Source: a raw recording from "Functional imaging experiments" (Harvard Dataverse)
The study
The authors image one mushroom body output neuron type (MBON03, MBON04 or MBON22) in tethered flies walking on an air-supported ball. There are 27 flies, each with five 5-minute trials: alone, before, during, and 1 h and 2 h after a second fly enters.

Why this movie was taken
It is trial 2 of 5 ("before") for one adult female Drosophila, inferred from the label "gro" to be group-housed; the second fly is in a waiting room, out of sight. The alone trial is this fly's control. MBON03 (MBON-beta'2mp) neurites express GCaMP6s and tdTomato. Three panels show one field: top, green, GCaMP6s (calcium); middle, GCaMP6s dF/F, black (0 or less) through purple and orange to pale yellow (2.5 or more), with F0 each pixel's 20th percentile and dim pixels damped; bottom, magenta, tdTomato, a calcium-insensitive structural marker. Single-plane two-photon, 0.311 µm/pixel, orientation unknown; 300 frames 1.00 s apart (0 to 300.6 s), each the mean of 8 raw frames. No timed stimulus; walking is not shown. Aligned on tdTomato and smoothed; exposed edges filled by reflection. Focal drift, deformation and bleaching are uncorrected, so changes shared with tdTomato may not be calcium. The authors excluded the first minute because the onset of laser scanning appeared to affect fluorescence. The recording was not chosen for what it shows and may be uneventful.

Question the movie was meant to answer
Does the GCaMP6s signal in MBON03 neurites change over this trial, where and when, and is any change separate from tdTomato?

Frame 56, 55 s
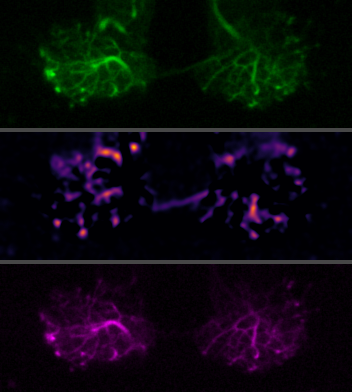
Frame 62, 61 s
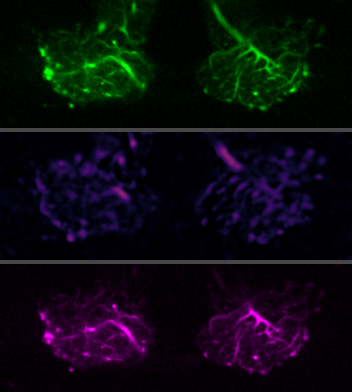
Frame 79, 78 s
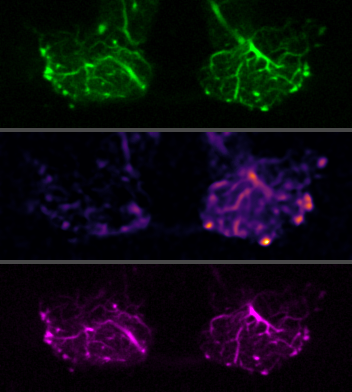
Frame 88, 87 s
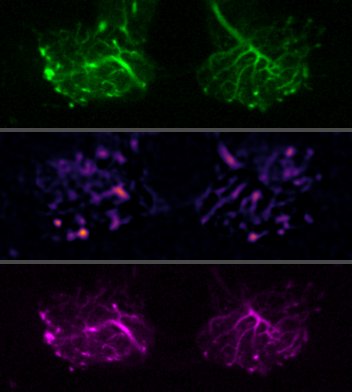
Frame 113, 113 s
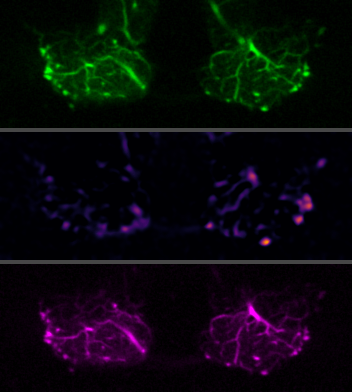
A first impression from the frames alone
One MBON03 arbor rises strongly while its partner stays low at about 78 s. Seen: at 78 s dF/F fills twigs and the space between them across the trunk-side arbor, while the partner is almost dark; the climb is already visible at 76 s. Earlier notes give GCaMP6s up about 28% from 75 s against about 15% for tdTomato. At 113 s the tdTomato pattern and hot swellings are similar, but the arbor between them is mostly dark, so depth alone explains the rise poorly. It lies outside the excluded first minute. Inference: one of the two MBON03 neurons received drive the other did not, without any timed stimulus. Tilt remains possible.

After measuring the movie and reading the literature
One memory neuron brightens without its mirror partner
In one fly with no timed stimulus, the calcium signal in one of a left-right pair of memory-output neurons rose for several seconds while its partner's did not; one strict count found three such one-sided rises in two of five recordings, all on the same side, against 28 periods when both rose together.

Untested first: there is no GFP control, volume, raw 8 Hz data, walking record or second fly, so cause and generality are open. One test went against a special event: phase-randomised versions of the same right-left trace reach this peak in 11% of runs.

MBON03 is one neuron per side, with its dendrite in the opposite mushroom body. If only this type is labelled here, the two arbors are the pair. Mostly they act together: their raw ratios correlate at 0.63-0.77 in all five trials.

Against that background the trunk-side arbor climbs from frame 76, peaks at frame 79 (78 s) and has largely returned by frame 85. GCaMP rises 24% and tdTomato 12%; the partner stays flat. Since the plane moves at 78-80 s, I compared each arbor with frames sharing its own tdTomato pattern. Right GCaMP is 1.33 times and tdTomato 1.11 times its matches; left 1.07 and 1.06. The references matter: against frames 128-129 the step is only about 15%, with tdTomato up 10%. A regression on tdTomato leaves +0.16 log units on the right and nothing on the left. The excess persists at frame 81 in another plane. Cut into halves, all parts of the right arbor rise and all parts of the left fall slightly. So a one-sided calcium rise, of about 12-17% beyond tdTomato, is well supported; a remaining +0.04 in matched tdTomato on the right means focus is not wholly removed.

Counted by one rule, such rises occur 3 times in 2 of 5 trials, all right-only, against 28 shared rises; tdTomato and half-arbor controls give none. The right arbor fluctuates 1.18-1.43 times as much, which favours right-only counts. Gain alone is insufficient at frame 79, where the regression-scaled residual is the trial's largest (z 3.1). Mismatch between arbors exceeds that between halves of one arbor in all five trials.

Averaging eight raw frames can blend planes within a second, and single-plane imaging can mimic activity by tilt. The blend affects both colours, so matching limits it, but a whole-arbor optical error that spares tdTomato is not excluded. The near-black partner is partly display scaling.

What is seen: a one-sided GCaMP rise in one fly. What is inferred: that one neuron received drive the other did not. Walking and turning lateralise some adult brain regions, with MBON03 not named in the passages I read; larval MBONs can keep odour laterality. I found no report of spontaneous one-sided MBON03 rises, but the source paper was not found. Next: align right-minus-left with the deposited treadmill turning in all MBON03 flies.

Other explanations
1. Focus or tilt as the whole cause: about 15%. For: the plane jumps at f78-81; right tdTomato rises about 11% with it; +0.04 remains after matching; all three counted events are on the same side. Against: matched frames have much lower GCaMP; the rise begins at f76-77, before the jump, and persists at f81 in another plane; tdTomato never passes the 0.08/0.02 thresholds. Tilt probably supplies the tdTomato-shared part.
2. Shared drive with larger right gain: about 5% as sole cause, likely as a contributor. Right fluctuations are 1.18-1.43 times the left's in all 5 trials, so a fixed threshold favours right-only events. Against: regression-scaled residual z 3.1 at f79, the left slightly falling.
3. Laser onset or bleaching: below 3%; later than 60 s, transient, one-sided, detrended.
4. GCaMP-rich, tdTomato-poor neurites or another labelled MBON in the field: about 5%. Against: uniform over the tdTomato-positive arbor.
5. Calcium bleed-through into the tdTomato channel could cause some of the tdTomato rise and would make ratios conservative; not testable here.

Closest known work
Nearest: PMC10168698 (Aimon 2023; passages read): walking changes activity brain-wide and some mirror-paired components are lateralised during turns. Same: spontaneous one-sided activity in behaving adult flies. Differs: the lateralised components named in the passages read are posterior slope, LAL and PPM2; MBON03 is not named. Left as new: one-sided spontaneous MBON03 rises, 3 in 5 trials of one fly.
PMC13537232 (larva, Sci Adv 2026; passages read): some larval MBONs keep odour laterality and their asymmetric activation biases turning. Differs: larva, one-sided odour.
PMC4273437 (Aso 2014; passages read): one MBON-beta'2mp per hemisphere, arborising in the contralateral beta'2mp. Anatomy only.
PMC4416108 (Owald 2015; passages read): odour responses of M4/6 neurons including MBON-beta'2mp; hemispheres treated as independent samples; no spontaneous left-right comparison in the passages read.
PMC7909955 (Li 2020; passages read): MBON03 wiring; no activity.
PMC6395010 (Aimon 2019; abstract only): global rise with walking.

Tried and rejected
Left-only events at during f159 and after-1h f186, and right-only events at main f130, after-1h f258 and alone f70, appeared as peaks in a looser listing but failed the uniform rule, so a claim of mismatches in both directions and repeats in two other movies was dropped. Raw log-ratio extremes at alone f266 and after-2h f66 were rejected: brightness falls in both channels. Regression extremes at during f99 and main f57 were rejected as probable focus glitches. After-1h f197 and after-2h f180, where right falls below left by -0.19 and -0.22, are larger than this event but adjoin plane excursions. f113 alone was rejected as reference because it is a trough. The 40 s right-side rise lies in the excluded minute.

